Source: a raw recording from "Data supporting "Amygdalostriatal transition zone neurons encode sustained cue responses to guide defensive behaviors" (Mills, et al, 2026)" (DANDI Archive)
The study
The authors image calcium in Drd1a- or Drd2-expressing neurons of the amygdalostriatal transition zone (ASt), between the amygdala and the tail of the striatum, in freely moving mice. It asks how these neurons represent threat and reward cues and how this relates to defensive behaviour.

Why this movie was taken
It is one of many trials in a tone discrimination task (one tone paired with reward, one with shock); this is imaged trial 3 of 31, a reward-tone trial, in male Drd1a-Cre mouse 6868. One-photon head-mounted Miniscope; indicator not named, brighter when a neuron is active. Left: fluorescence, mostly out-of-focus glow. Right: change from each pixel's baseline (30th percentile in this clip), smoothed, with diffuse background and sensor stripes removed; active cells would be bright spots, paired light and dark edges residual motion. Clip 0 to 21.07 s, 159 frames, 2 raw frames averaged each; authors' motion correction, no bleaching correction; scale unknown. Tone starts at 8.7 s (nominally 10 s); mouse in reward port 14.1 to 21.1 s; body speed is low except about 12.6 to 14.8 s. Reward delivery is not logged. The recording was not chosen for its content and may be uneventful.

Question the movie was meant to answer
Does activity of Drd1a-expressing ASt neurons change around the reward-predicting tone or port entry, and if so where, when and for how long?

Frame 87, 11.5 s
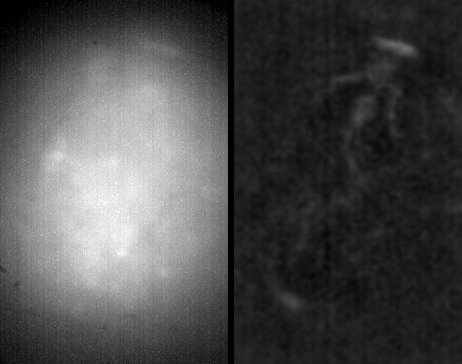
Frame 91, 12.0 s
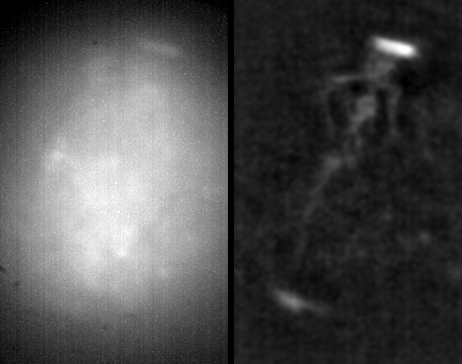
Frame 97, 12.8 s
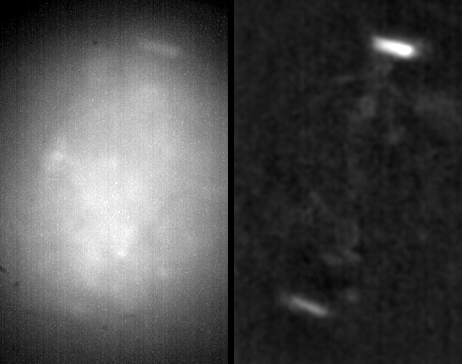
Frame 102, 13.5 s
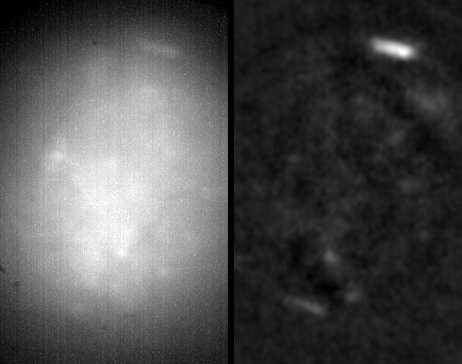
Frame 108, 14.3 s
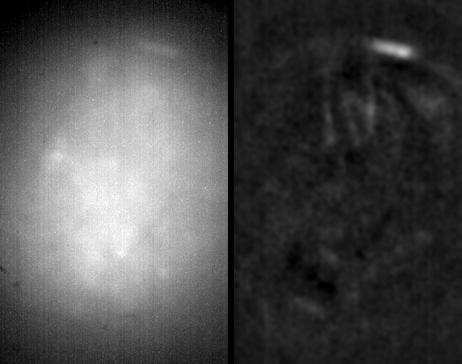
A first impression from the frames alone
The rim source fires again with the same branches, in a different behavioural state. Seen in the frames: after two slow decays, the rim source rises abruptly at about 11.2 s and 19.2 s. Each time a side branch and deep-going branches appear at matching positions, and they fade before the source does. The first rise is in the tone before movement; the second is in the port while the mouse is nearly still. Established knowledge: thin dendrites usually clear calcium faster than a soma. Inference: this is one off-axis Drd1a neuron with its dendrites, whose firing is not exclusive to anticipation or locomotion. Its elongation along the rim, shared by the opposite sources, fits off-axis astigmatism of a compact source.

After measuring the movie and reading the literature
Same nearby branches light with edge spot, twice
In one 21-second recording from one mouse's amygdala-striatum border, a bright spot at the lens edge lit up twice and both times (2 of 2) the same fine nearby lines lit with it, which would fit a single nerve cell and its branches, although no structural image shows that they are joined.

What cannot be tested comes first: no structural stack or calcium-independent channel exists, and no second trial of this mouse is available, so whether the bright lines join the edge source is unknown. One part of the finding failed: the deep-going branches do not repeat.

The source rises twice in the clip, at 11.2 s during the reward tone and at 19.2 s in the port. At both rises, 2 of 2, the same lines appear just below it. With the source excluded the two maps match at r=0.78, best at zero shift, and none of 2,274 shifted placements exceeded 0.42. No third match exists in the clip.

Could processing have made this? The clip averages two raw frames, and the change panel is smoothed and high-passed. Rebuilding the maps from the fluorescence panel gave r=0.89-0.91 with other filters, 0.91 with the source masked first, 0.95 with no high-pass and 0.74-0.83 before the later field-wide glow; motion templates explain only 5-7%. The authors' motion correction and the 8-bit copy remain upstream. The excerpt limits us to two events.

The deep diagonal, angular loop and opposite rim source belong to the first event alone (deep r=0.15). Different lines cross the same area at 14.3 and 18.0 s with no source rise, and lift a simple branch trace to 0.38 against 0.8 at the second event. Lines here need not all belong to one cell.

In the first event branches halve in 0.54-0.67 s against 2.3 s for the source, and are not a scaled copy (R2 0.34). In the second they halve in 0.67-0.80 s against 0.93-0.99 s, and a scaled copy fits (R2 0.82). "They fade before the source" is therefore clear in 1 of 2.

The source's long axis follows the rim within 2 degrees, as does a rim source in mouse 6921, and a mid-field spot is round; the opposite rim source is 8 degrees off. GRIN astigmatism is plausible, not proven.

I infer one Drd1a neuron with proximal dendrites, about 60%; co-active neighbouring neurites are the main rival, about 28%. The nearest opened paper, PMC6338468, already shows faster, leading neurite signals in striatum by one-photon endoscope; PMC6974354 shows soma-dendrite coupling independent of locomotion. The source-paper passages I read report cell-level responses. Nominal reward at about 11.7 s falls inside the first rise, so calling it anticipatory is unsafe, and one event per behavioural state supports no coding claim. What is left is one tidy example in one mouse.

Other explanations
1. Neurites of other Drd1a cells, or a local neuropil patch, co-active with the rim source: about 28%.
For: other line sets in the same area without the source; deep lines and lower source join only E1; branches reach half-height 0.2 s before the source in E1 (0.02 s in E2).
Against: same pattern at both rises, absent otherwise. Two events cannot exclude repeated co-activity.

2. Scattered or reflected source light: about 4%.
For: adjacent to a bright source; E2 alone fits a linear copy (R2 0.82).
Against: E1 R2 0.34; thin branching shape.

3. Motion, focus shift or background subtraction: about 4%.
For: residual motion near 13.1 s and a global glow at 19.74 s.
Against: shift range at most 0.34 px, motion templates explain 5-7%, pattern survives masking, no high-pass and pre-glow frames. Axial focus shift was not measured.

4. Vessel or haemodynamic contrast: about 4%.
For: some lines look vessel-like; no calcium-independent channel exists.
Against: bright, onset within 0.13 s of the source.

5. For the source shape only: a truly elongated structure at the rim instead of astigmatism; not separable without a stack.

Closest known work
Nearest: PMC6338468 (opened in part). Same: one-photon microendoscope in striatum of freely moving mice; neurite (neuropil) signal leads the soma and decays faster, attributed largely to back-propagating spikes. Differs: cholinergic interneurons, diffuse neuropil. Left as new: only a single-clip example of a spatially resolved, recurring line pattern beside a Drd1a ASt source.

PMC6974354 (opened in part). Same: strong soma-dendrite coupling in awake mice unaffected by locomotion, slower rise and decay in soma, loss of events with distance. Differs: layer 5 pyramidal cells, two-photon, sparse labelling.

PMC10838304 (opened in part). Same: 0.5 mm GRIN lenses have strong off-axis astigmatism that hides dendrites. Differs: two-photon optics method.

Not opened (abstracts only): PMC12048154 (GRIN aberrations), PMC4166350 (dendritic plateaus in spiny neurons), PMC6664352 (review of compartment signals).

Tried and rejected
- Scattered-light copy: rejected for E1 only; undecided in E2.
- Chance overlap of maps: rejected (shift null; sliding search).
- Filtering, source halo or later glow making the match: rejected.
- Lateral motion making the lines: rejected (5-7% of variance).
- Same branches without the source: the specific pattern no; a simple flank-subtracted trace does rise to 0.38 with other lines at 14.3 s.
- Whole-arbour repeat including the deep path: not supported.
- Automatic search for such lines in other movies: run, too insensitive to be decisive.
- No lengths in micrometres: scale not recorded.

